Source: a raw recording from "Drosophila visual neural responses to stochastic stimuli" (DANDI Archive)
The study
The authors image neurons of the motion-detection circuit in the optic lobe of living fruit flies during visual stimulation. They alter ion channel expression in single cell types to ask how the timing of excitatory and inhibitory inputs to the direction-selective T4 (light edges) and T5 (dark edges) cells relates to speed tuning.

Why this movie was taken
It is one of many recordings, from control and manipulated flies. This female is, going by its label, a genetic control: cac RNAi transgene with no target cell type. T4 and T5 express GCaMP6f (brighter when calcium rises); two-photon, 930 nm. Left: fluorescence, fixed contrast. Right: dF/F against each pixel's 25th percentile in the clip, -34.3% (black) to +387.2% (white), so no change is dark grey. The clip runs 0 to 59.69 s, 195 frames, each averaging 4 raw frames (780 of 12762) at a stated 13 Hz. Scale not recorded. The session included isolated bars, but what was shown in this clip, and when, is not stored. Stripes or uniform flicker are probably stray stimulus light; motion correction can leave jumps and black margins. Bleaching is uncorrected; averaging blurs fast events. No structures are labelled.

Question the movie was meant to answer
Do T4 and T5 calcium signals change during this session in a control fly, and if so where and when?

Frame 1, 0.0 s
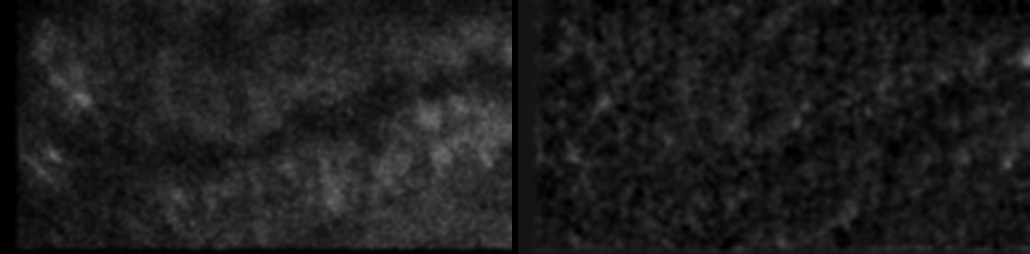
T4 and T5 neurons are the fly's first strongly direction-selective cells. T4 dendrites in the medulla compare inputs driven by light edges, and T5 dendrites in the lobula do the same for dark edges. In both, excitation and inhibition arrive from neighbouring points in space with different delays, so an edge moving the preferred way depolarizes the cell and calcium enters through voltage-gated channels. Their axons end in four lobula plate layers, one per preferred direction. The study alters channels in single cell types to shift those delays and test speed tuning. This fly carries the cac RNAi transgene (cac encodes a presynaptic calcium channel subunit) without a driver for a target cell type, so its circuit should be essentially intact.

T4/T5 processes fill two broad, mottled bands of GCaMP6f fluorescence separated by a darker gap. These could be terminals in lobula plate layers or neighbouring neuropils; nothing here settles which, or separates T4 from T5. A few brighter clumps and short strands are probably terminals or neurites, their brightness reflecting indicator level as well as calcium.

The population is near its resting calcium now: dF/F is close to zero almost everywhere, and the few small raised spots could be weak local activity or photon noise.

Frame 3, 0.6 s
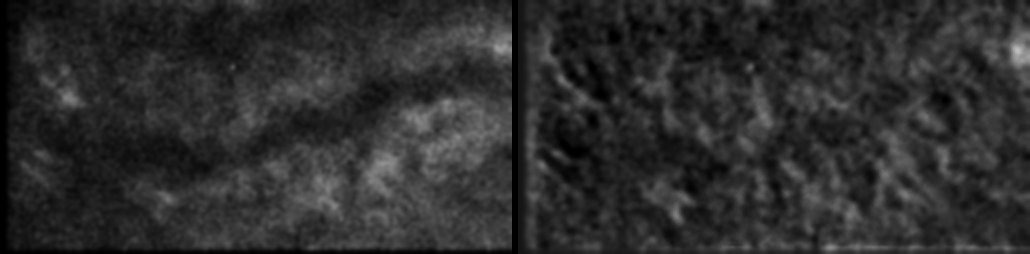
The T4/T5 population brightens within the first 0.3 s, and a small group of processes at the edge of the field, at the end of the upper band, probably takes up calcium most strongly. That compact patch, only faintly raised at first, is brightest at 0.3 s and then dims partly while staying above baseline. A fast rise with slower decay would fit GCaMP6f reporting a brief depolarization that opens voltage-gated calcium channels, but one peak cannot show a visual cause, and the patch is cut off by the field boundary, so processes sliding into view could contribute.

Both bands also rise together, by roughly half of their resting brightness along most of their length at 0.6 s, while the gap between them hardly changes. Stray stimulus light would lift the gap as well, so a calcium rise shared by many T4/T5 processes is plausible. The brain moved too: landmarks shift, and strands at the opposite end show paired light and dark dF/F edges, which I would not read as activity.

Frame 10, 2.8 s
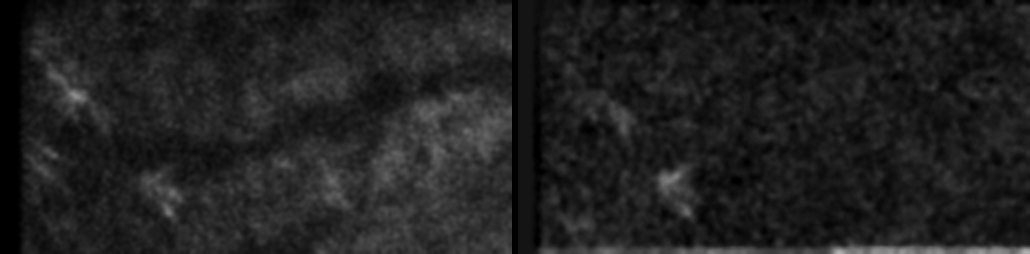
A cluster of T4/T5 processes at the dim end of the lower band probably takes up calcium. Already weakly raised, it develops a compact peak at 2.5 s, is strongest and broader at 2.8 s, and neighbouring tissue stays near baseline while the brain shifts little. A signal this confined suggests depolarization of one or a few cells opening voltage-gated calcium channels, as when an edge enters a small patch of visual space, although a slight focus change could also bring a bright neurite into plane. Strands at the same end of the upper band are less convincing: their raised dF/F lies beside their brightest point and fades by 2.8 s, as displacement could produce.

The wider brightening declines smoothly, with nearly half left at 1.8 s and a little at 2.8 s, and does not follow the brain's sideways shifts step by step. The bands keep the same fine texture as at rest while it lasts. This favours a shared calcium rise that pumps and buffers then clear, perhaps to the start of imaging or of a stimulus, more than a focus change. The field-edge patch falls faster, and is mostly gone by 1.8 s.

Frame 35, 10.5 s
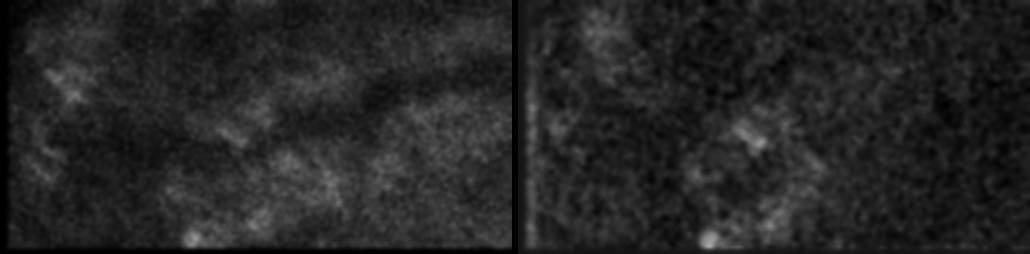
Several separate groups of T4/T5 processes take up calcium in turn by 10.5 s, after a quiet period. A broad group near the dim end of the upper band rises first, at 9.5 s, peaks near 10.2 s and is already fading. A short segment on the upper band's margin at the gap follows from 9.8 s, then patches of the lower band opposite it, while the far half of both bands stays near baseline. All but a few spots were near baseline at 9.2 s.

Five other flies recorded in the same kind of session begin a population rise within about a second of this moment, so a visual stimulus with a common schedule is the likely cause, though what was shown is unknown. It probably depolarizes cells with different receptive fields one after another. The gap looks partly bridged and the texture alters slightly, so focus may add to the rise. The compact spot at the field boundary, faint at 9.2 s, could partly have slid into view.

The cluster seen at 2.8 s is gone by 4.0 s while nearby strands persist in place, which strengthens its reading as a brief calcium transient.

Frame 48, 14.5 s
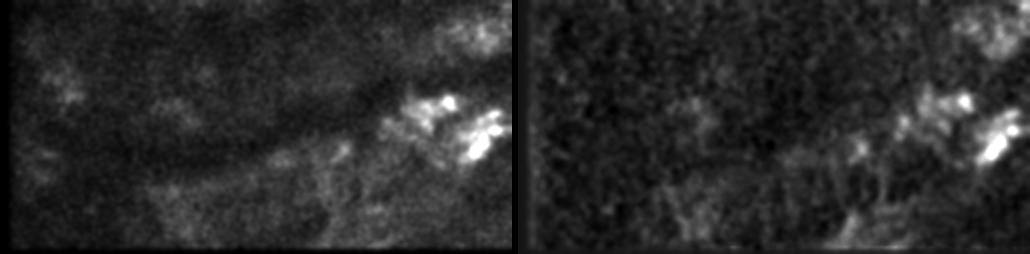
T4/T5 activity sweeps along the lower band from the dim end toward the bright end, as an edge crossing neighbouring receptive fields would produce in a retinotopic map. An oblique strand at the dim end lights at 11.7 s; the peak then moves steadily onward, very strong at 12.3 s, and reaches a third of the field's length farther along by 13.2 s, fading behind as it goes. Clumps in the upper band light beside the advancing peak from 12.6 s and last weakly to 14.2 s. The brain shifts far less than the signal travels, so displacement cannot explain it. Depolarization passing from cell to cell's neighbour, each opening its own voltage-gated calcium channels, fits best.

At 14.5 s the bright end of both bands lights abruptly in strong clumps, where little was raised at 14.2 s. Position and time suit a continuation of the same sweep, although the stretch between responds only weakly. Four of five other flies show a sweep along the same axis, in the same orientation, at this time, so a scheduled moving stimulus is the likely cause. Midway processes in the lower band, raised from 11.1 s, stay active alongside and are not part of the sweep.

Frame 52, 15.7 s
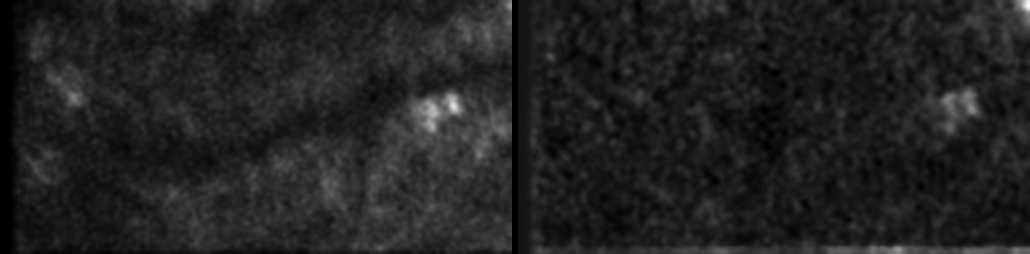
The T4/T5 groups at the bright end of the bands reach peak calcium and then clear most of it within about a second. Both lower-band clumps are strongest near 14.8 s. The one at the field edge falls first, to about a third of its peak by 15.4 s and nearly to rest by 15.7 s. Its neighbour beside the gap is still close to its peak at 15.4 s and down to less than half at 15.7 s. The upper-band clump fades too.

Neighbours that decline at different times while holding their positions are better explained by separate calcium transients than by a focus shift, which would dim them together. Voltage-gated entry probably stops as the cells repolarize, and pumps and buffers then lower calcium. A stimulus leaving adjacent receptive fields could stagger this, but the clump farther along the sweep clears first, so cells must also differ in how long they stay driven. The corner spot lit from 14.8 s is cut off by the boundary and could have slid in. Elsewhere the population is near rest.

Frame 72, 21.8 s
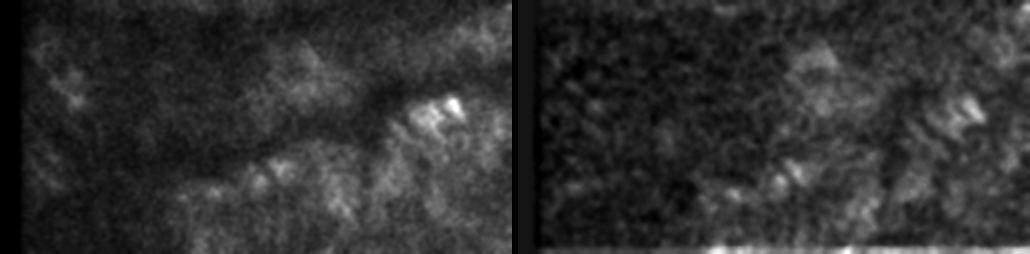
The T4/T5 population rests for about four seconds, then brightens across many processes at once. The clump beside the gap is back near baseline by 16.6 s, completing its decay, and both bands stay there through 20.3 s apart from faint, isolated spots.

By 20.9 s dF/F rises diffusely through the brighter half of both bands. By 21.8 s it sharpens into small clumps along the lower band's margin, a broad upper-band patch across the gap and the same clump beside the gap as before, while the dim end stays near rest. The clump's return in the same place suggests its cells can be driven again within seconds.

The cause of the diffuse part is open. None of five other flies in the same kind of session begins a rise here, so a scheduled stimulus is less likely than activity or movement particular to this fly. The brain shifts sideways, strands at the dim end show paired light and dark edges at 20.9 s, and the lower band's margin changes shape; yet most of the bands' texture remains, so added calcium could contribute. The compact peaks are better evidence of calcium entry than the general brightening.

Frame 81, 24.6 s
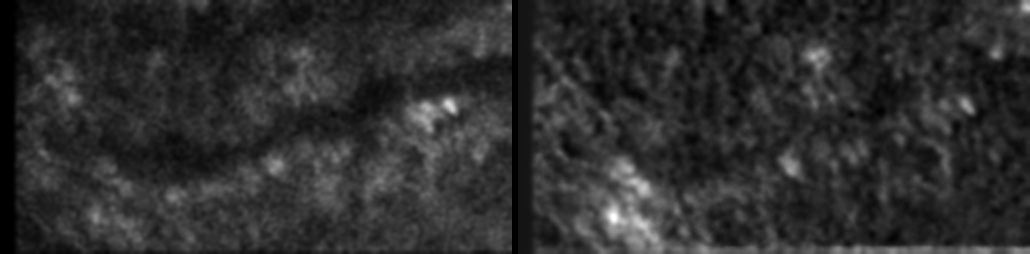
T4/T5 activity starts at the dim end of the lower band and moves inward, while the clump beside the gap fires again. Two patches light along the dim field edge at 24.0 s, and by 24.6 s bright clumps lie farther inward in the lower band. This is the tissue, and the direction, of the sweep at 11.7 to 12.3 s, so an edge again entering those receptive fields is a likely cause. The gap and lower band look fuller here, so focus may add to the rise, but it does not explain a peak that travels.

The clump beside the gap is strong at 22.2 s, dips at 22.8 s, is strongest at 23.7 s and has fallen by half at 24.6 s. The dip comes with paired light and dark dF/F edges, so movement could exaggerate it. From 23.4 to 24.0 s, however, the clump rises and falls almost in place, supporting repeated calcium entry in the same few cells. A lower-band margin spot also peaks at 23.7 s, while a deeper lower-band patch is raised only at 22.5 to 22.8 s.

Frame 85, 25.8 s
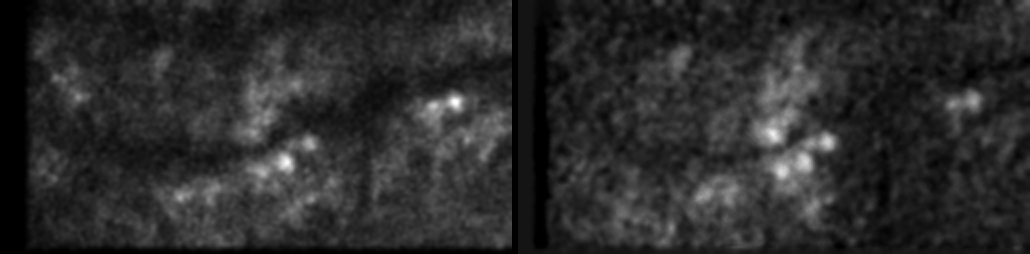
T4/T5 activity completes a second sweep, from the dim end to midway along both bands. The dim-end clumps of 24.6 s fade at 24.9 s as the peak moves on; by 25.2 s it lies midway toward the gap on both sides, by 25.5 s farther along the upper band, and by 25.8 s compact clumps are strong on both sides of the gap. The repeatedly active clump beside the gap, quiet at 25.5 s, also lights. The lower-band peak covers about a third of the field's length between 24.9 and 25.8 s while the brain shifts very little.

This ordered advance is what an edge crossing neighbouring receptive fields would produce in a retinotopic map, and it explains the rapid loss at the dim end better than a change of focus: those cells are simply left behind. Three of five other flies show a sweep in the same orientation at this time, which points to a scheduled moving stimulus. Facing clumps might be terminals in adjacent layers serving the same visual location, but that is a guess. The later clumps look sharper too, so refocusing may add to their rise.

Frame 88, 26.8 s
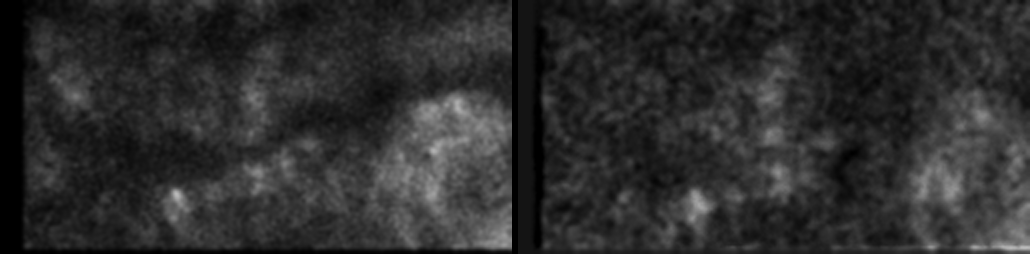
The midway T4/T5 clumps probably clear calcium over a second or more, as entry stops and pumps and buffers catch up. They remain raised on both sides of the gap at 26.2 s and have fallen to about half of their peak by 26.8 s. The repeatedly active clump beside the gap also weakens by 26.5 s.

A spot farther toward the dim end of the lower band, only modestly raised at 25.8 s, peaks at 26.5 s and then falls. Its cells probably take up calcium: the spot stays in place through these frames once brain shifts are allowed for, although dim-end strands show paired light and dark edges and movement may inflate it. It lies behind the advance I described, so one edge sweeping toward the bright end would not explain everything.

Two deeper patches at the bright end rise by 26.5 s, then merge into a broad, rounded region by 26.8 s. The sweep would reach the bright end about now, so some calcium entry is plausible, but such a sudden change in tissue outline is better explained by another part of the neuropil entering focus.

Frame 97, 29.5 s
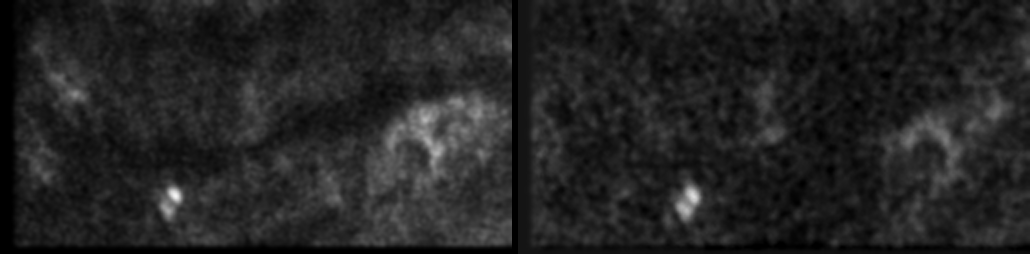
A pair of T4/T5 processes toward the dim end of the lower band probably holds raised calcium for more than two seconds. They brighten at 27.1 s, are strongest at 27.4 to 27.7 s and stay high at 29.5 s, in one place, while neighbouring tissue settles toward baseline. Repeated or sustained depolarization could keep voltage-gated entry ahead of clearance, though a bright neurite remaining in focus could look similar. Both lobes persist, so the doubling at 26.5 s is probably real structure.

At the bright end, the rounded region resolves by 27.1 s into a branched arc around a dark hollow, supporting tissue entering focus. Its stem stays very bright from 27.1 to 28.9 s and then drops to less than half by 29.5 s, although the arc's outline remains. That stem could therefore carry a sustained calcium signal on top of the focus change, but its shape also shifts between frames. The midway clumps stay low, consistent with recovery.

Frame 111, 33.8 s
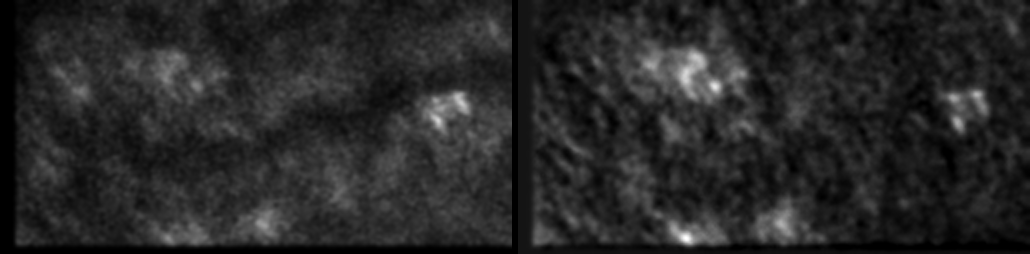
T4/T5 activity shifts from the bright end to the other half of the bands, the reverse of the earlier sweeps. At the bright end the arc's stem fades by 31.1 s, returns as a crescent at 31.7 s and brightens at 32.3 s; because the tissue outline persists, part of this is probably renewed calcium entry. By 32.9 s the same clump beside the gap that fired earlier is strongest, in its old position, with a smaller upper-band group across from it, and it falls to half by 33.8 s.

A broad group toward the dim end of the upper band then rises strongly within about 0.6 s, along with two lower-band clumps near the field edge, one already faint at 33.2 s. A stimulus moving the other way across the visual map could recruit these cells next, but streaked dF/F and altered texture suggest movement inflates the rise.

The sustained pair in the lower band clears its calcium: it falls through 30.2 s, lingers weakly through 31.7 s and is gone by 32.3 s, while dim-end strands stay in place. This favours ended calcium entry over lost focus. A neighbour nearer the dim end is raised only at 31.1 s.

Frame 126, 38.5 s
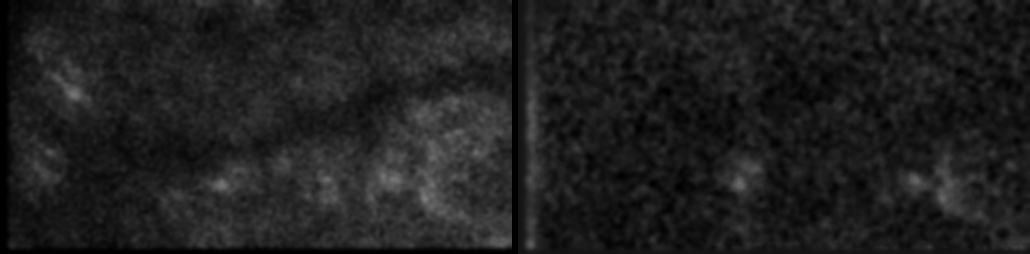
T4/T5 activity sweeps on toward the dim end, opposite in direction to the first two sweeps. At 34.5 s an upper-band group and a clump across the gap in the lower band are both very bright; the lower peak moves to its strongest point nearer the dim end at 34.8 s and shrinks to an oblique strand by 35.1 s, and by 35.4 to 35.7 s the processes around the dim-end strands are raised in the upper band while those behind have faded. An edge moving the other way over a retinotopic map would recruit cells in this order, and four of five other flies show a sweep of this orientation at this time. Displacement streaks at 35.4 s and a darkened lower band mean movement and focus sharpen the changes, but the travelling order is not theirs.

The population does not return to rest at once. At 36.0 s the midway lower band is still up by nearly half and the clump beside the gap lights again; both decline to near baseline by about 38 s, perhaps a slower response in cells the edge has passed.

By 38.5 s, a compact midway spot and the arc's stem rise modestly. The spot may be new calcium entry; the stem reappears with the arc's outline, so refocusing is a strong alternative.

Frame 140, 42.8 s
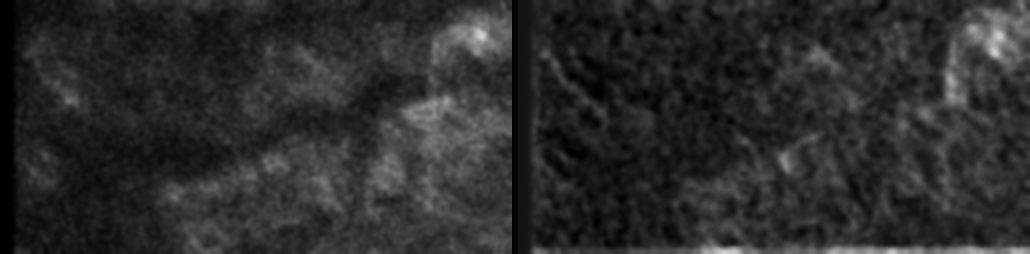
The T4/T5 population returns to rest, then a group of processes at the bright end of the upper band probably takes up calcium as the brain moves. The midway spot weakens by 39.1 s and is gone by 40.0 s while dim-end strands stay in place, which strengthens its reading as a brief calcium transient. The arc's stem fades together with its outline, so lost focus explains that change better. Both bands then stay near baseline through 41.2 s.

By 42.2 s a hooked process or cluster of terminals, not distinct at 41.2 s, is strongly bright, with one limb reaching toward the gap; it remains so at 42.8 s. Strong voltage-gated calcium entry could explain its brightest parts. However, dim-end strands show displacement edges and the lower band's outline changes, so tissue entering focus may account for much of the hook. The weaker, wider rise by 42.8 s, including a branched midway spot, is probably largely movement.

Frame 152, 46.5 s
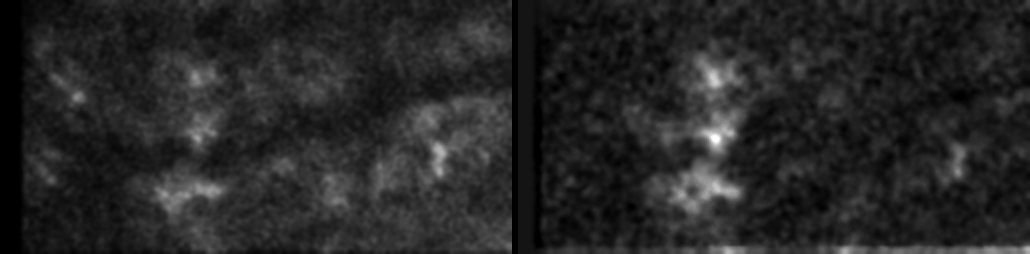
Three groups of T4/T5 processes toward the dim end take up calcium almost together, lining up across both bands. At 45.8 s this tissue is at baseline, but by 46.5 s compact clumps are strong within the upper band, at its gap margin and across the gap in the lower band. Dim-end strands show little displacement streaking now, and the tissue between and beyond the clumps stays dark. Rapid voltage-gated calcium entry is therefore more convincing here than in most earlier rises. In the lobula plate, T4/T5 layers carry aligned retinotopic maps, so one stimulus location could recruit such a column, though these layers are not identified here. A small branched process at the bright end of the lower band rises too.

Before this, the hook loses its gap-reaching limb by 43.4 s and the rest by 44.0 s, which favours lost focus, perhaps with calcium clearance in its brightest part. Mottled rises at 44.6 and 45.2 s accompany displacement streaks and are probably mostly movement.

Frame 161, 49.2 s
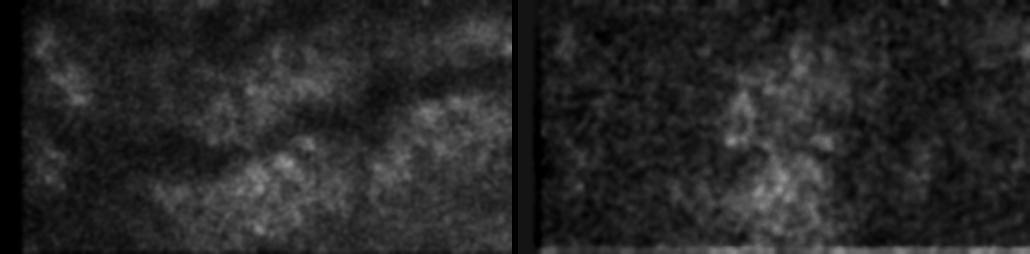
The T4/T5 column does not simply switch off: its lower-band activity travels toward the dim end over about a second. The peak steps away from the column at 46.8, 47.1 and 47.4 s, weakening as it goes, until at 47.7 s only faint signal remains near the dim-end strands, where streaks make it uncertain. The upper group spreads into a ring that follows more loosely. This is the direction of the sweep at 34.5 to 35.7 s, and three of five other flies show such a sweep at this time, so an edge crossing neighbouring receptive fields is the likely cause; repolarization and calcium clearance follow behind it. The branched bright-end process peaks later, at 46.8 s, weakens, partly recovers at 48.3 to 48.6 s and is near baseline by 49.2 s.

Midway processes then become active behind the sweep. A patch at the upper band's gap margin rises at 48.0 s amid streaks that suggest movement, and persists weakly. Across the gap, a lower-band clump forms at 48.3 s, peaks at 48.6 to 48.9 s and gives way to a broad, mottled rise by 49.2 s. The compact peak probably reflects calcium entry; the later breadth could be wider recruitment or tissue entering focus.

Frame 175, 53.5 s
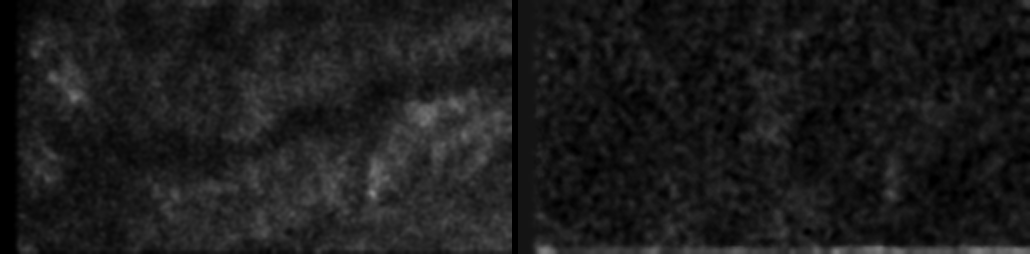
The same pair of T4/T5 processes that held calcium near 27 to 30 s takes it up again, strongly and briefly. Their region is only diffusely raised at 51.4 s, two adjacent lobes become very bright at 52.0 s in the place they occupied before, a weaker, elongated strand remains at 52.9 s, and nothing is left by 53.5 s. Weak displacement streaks at 52.0 s cannot easily explain so compact a peak, so rapid voltage-gated entry followed by clearance fits best, although the changed shape at the end means focus may also contribute. These cells therefore do not always respond for two seconds or more: how long they stay raised probably depends on how long they are driven.

Before this, the broad lower-band rise contracts by 49.8 s to a strip along the gap margin, which favours tissue passing through focus for its breadth. Streaks make the 50.8 s rise mostly movement. A short process in the bright-end half peaks at 51.1 to 51.4 s and weakens, possibly another local transient. By 53.5 s the population is near rest, with only faint traces there and in the upper band.

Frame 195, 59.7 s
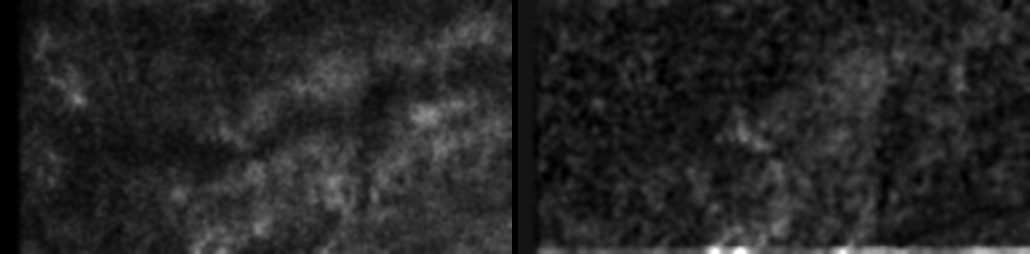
T4/T5 cells stay near resting calcium for more than four seconds, with only a weak local rise in the upper band, and then begin a new population response. A midway process beside the gap is slightly raised at 54.5 s, peaks at 55.4 s as it extends deeper into the band, and fades by 56.6 s; a fainter patch lies nearer the bright end at 57.5 s. The dim-end strands persist, so modest calcium entry is possible, but changing texture makes this uncertain.

Lower-band clumps at the field boundary are visible from 57.8 to 58.2 s, clumps deeper in the lower band follow at 59.1 s, and by 59.7 s the upper band brightens broadly and a short process at the gap margin becomes distinct. The pattern resembles the one at 10 to 11 s, before the first sweep, and five other flies also begin a rise between about 57 and 59 s, so a repeated stimulus is a likely cause. The gap is partly bridged and lower-band texture changes, so focus probably adds to the breadth.

Over the clip, T4/T5 signals do change, most convincingly as four sweeps along the bands, two in each direction. Without stimulus records, these show neither direction selectivity nor speed tuning.

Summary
T4 and T5 neurons compare delayed excitatory and inhibitory inputs from neighbouring points in space. Light edges drive T4 and dark edges drive T5; depolarization opens voltage-gated calcium channels, and GCaMP6f brightens. With no target cell type for the cac RNAi, this circuit should be essentially intact.

Between quiet spells at unchanged resting brightness, activity sweeps along the bands four times. Two sweeps run from the dim toward the bright end: 11.7 to 13.2 s, probably continuing into the bright-end clumps at 14.5 to 15.4 s, and 24.0 to 25.8 s. Two run back toward the dim end: about 32.9 to 35.7 s, and 46.5 to 47.7 s. Each covers roughly a third of the field's length in about 1 to 1.5 s where it is followed most clearly. Some groups respond outside the sweeps, notably the clump beside the gap (22 to 24 s, 36.0 s) and a lower-band pair (27.1 to about 30 s, again at 52.0 s). Broader rises occur at 0.3 to 2 s, 9.5 s, 20.9 s and 59 s. Tissue entering focus probably explains much of the rounded region (26.8 s) and the hook (42.8 s), and movement most of the mottled rise at 45 s.

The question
Yes for where and when; the cause is only inferred. T4/T5 calcium signals change as travelling and local transients, mostly lasting one to three seconds. The sweeps are the clearest evidence: their peaks move far more than the brain does. Other flies in the same kind of session, controls and a potassium-channel group, sweep in the same order and orientation near 12.5, 25, 34.5 and 47 s, and all five begin broader rises near 9 and 58 s. A shared stimulus schedule, probably a moving edge or bar, is therefore the best explanation, although no stimulus record confirms it. Onsets at 20.9 and 42 s are not matched in the other flies, and tissue or movement changes there, so they are weaker evidence of visual responses. The movie cannot separate T4 from T5, identify layers, or show speed tuning, and one control fly cannot show any effect of channel manipulation.

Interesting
1. T4/T5 groups facing each other across the gap rise nearly together during sweeps (25.8, 34.5, 46.5 s). They could be terminals serving one visual location in aligned layers. Coactivity is fairly certain, the anatomy is not. Layer markers and mapped receptive fields would test it.

2. The lower-band pair stays raised for over two seconds at 27.1 to 29.5 s but clears within about 1.5 s when the same pair peaks again at 52.0 s. This argues for different drive rather than slow clearance in those cells. Confidence is moderate, because focus changes nearby. Repeated identical stimuli, imaged in volumes alongside a calcium-insensitive marker, would test it.

3. The dim end of the lower band responds strongly to sweeps in both directions. Each lobula plate layer receives T4/T5 subtypes preferring one cardinal direction (PMC7655108), so this band may mix subtypes, or the stimuli may have differed in more than direction. Confidence is low. Aligning stimulus logs with the recording and testing all four directions in one plane would decide.

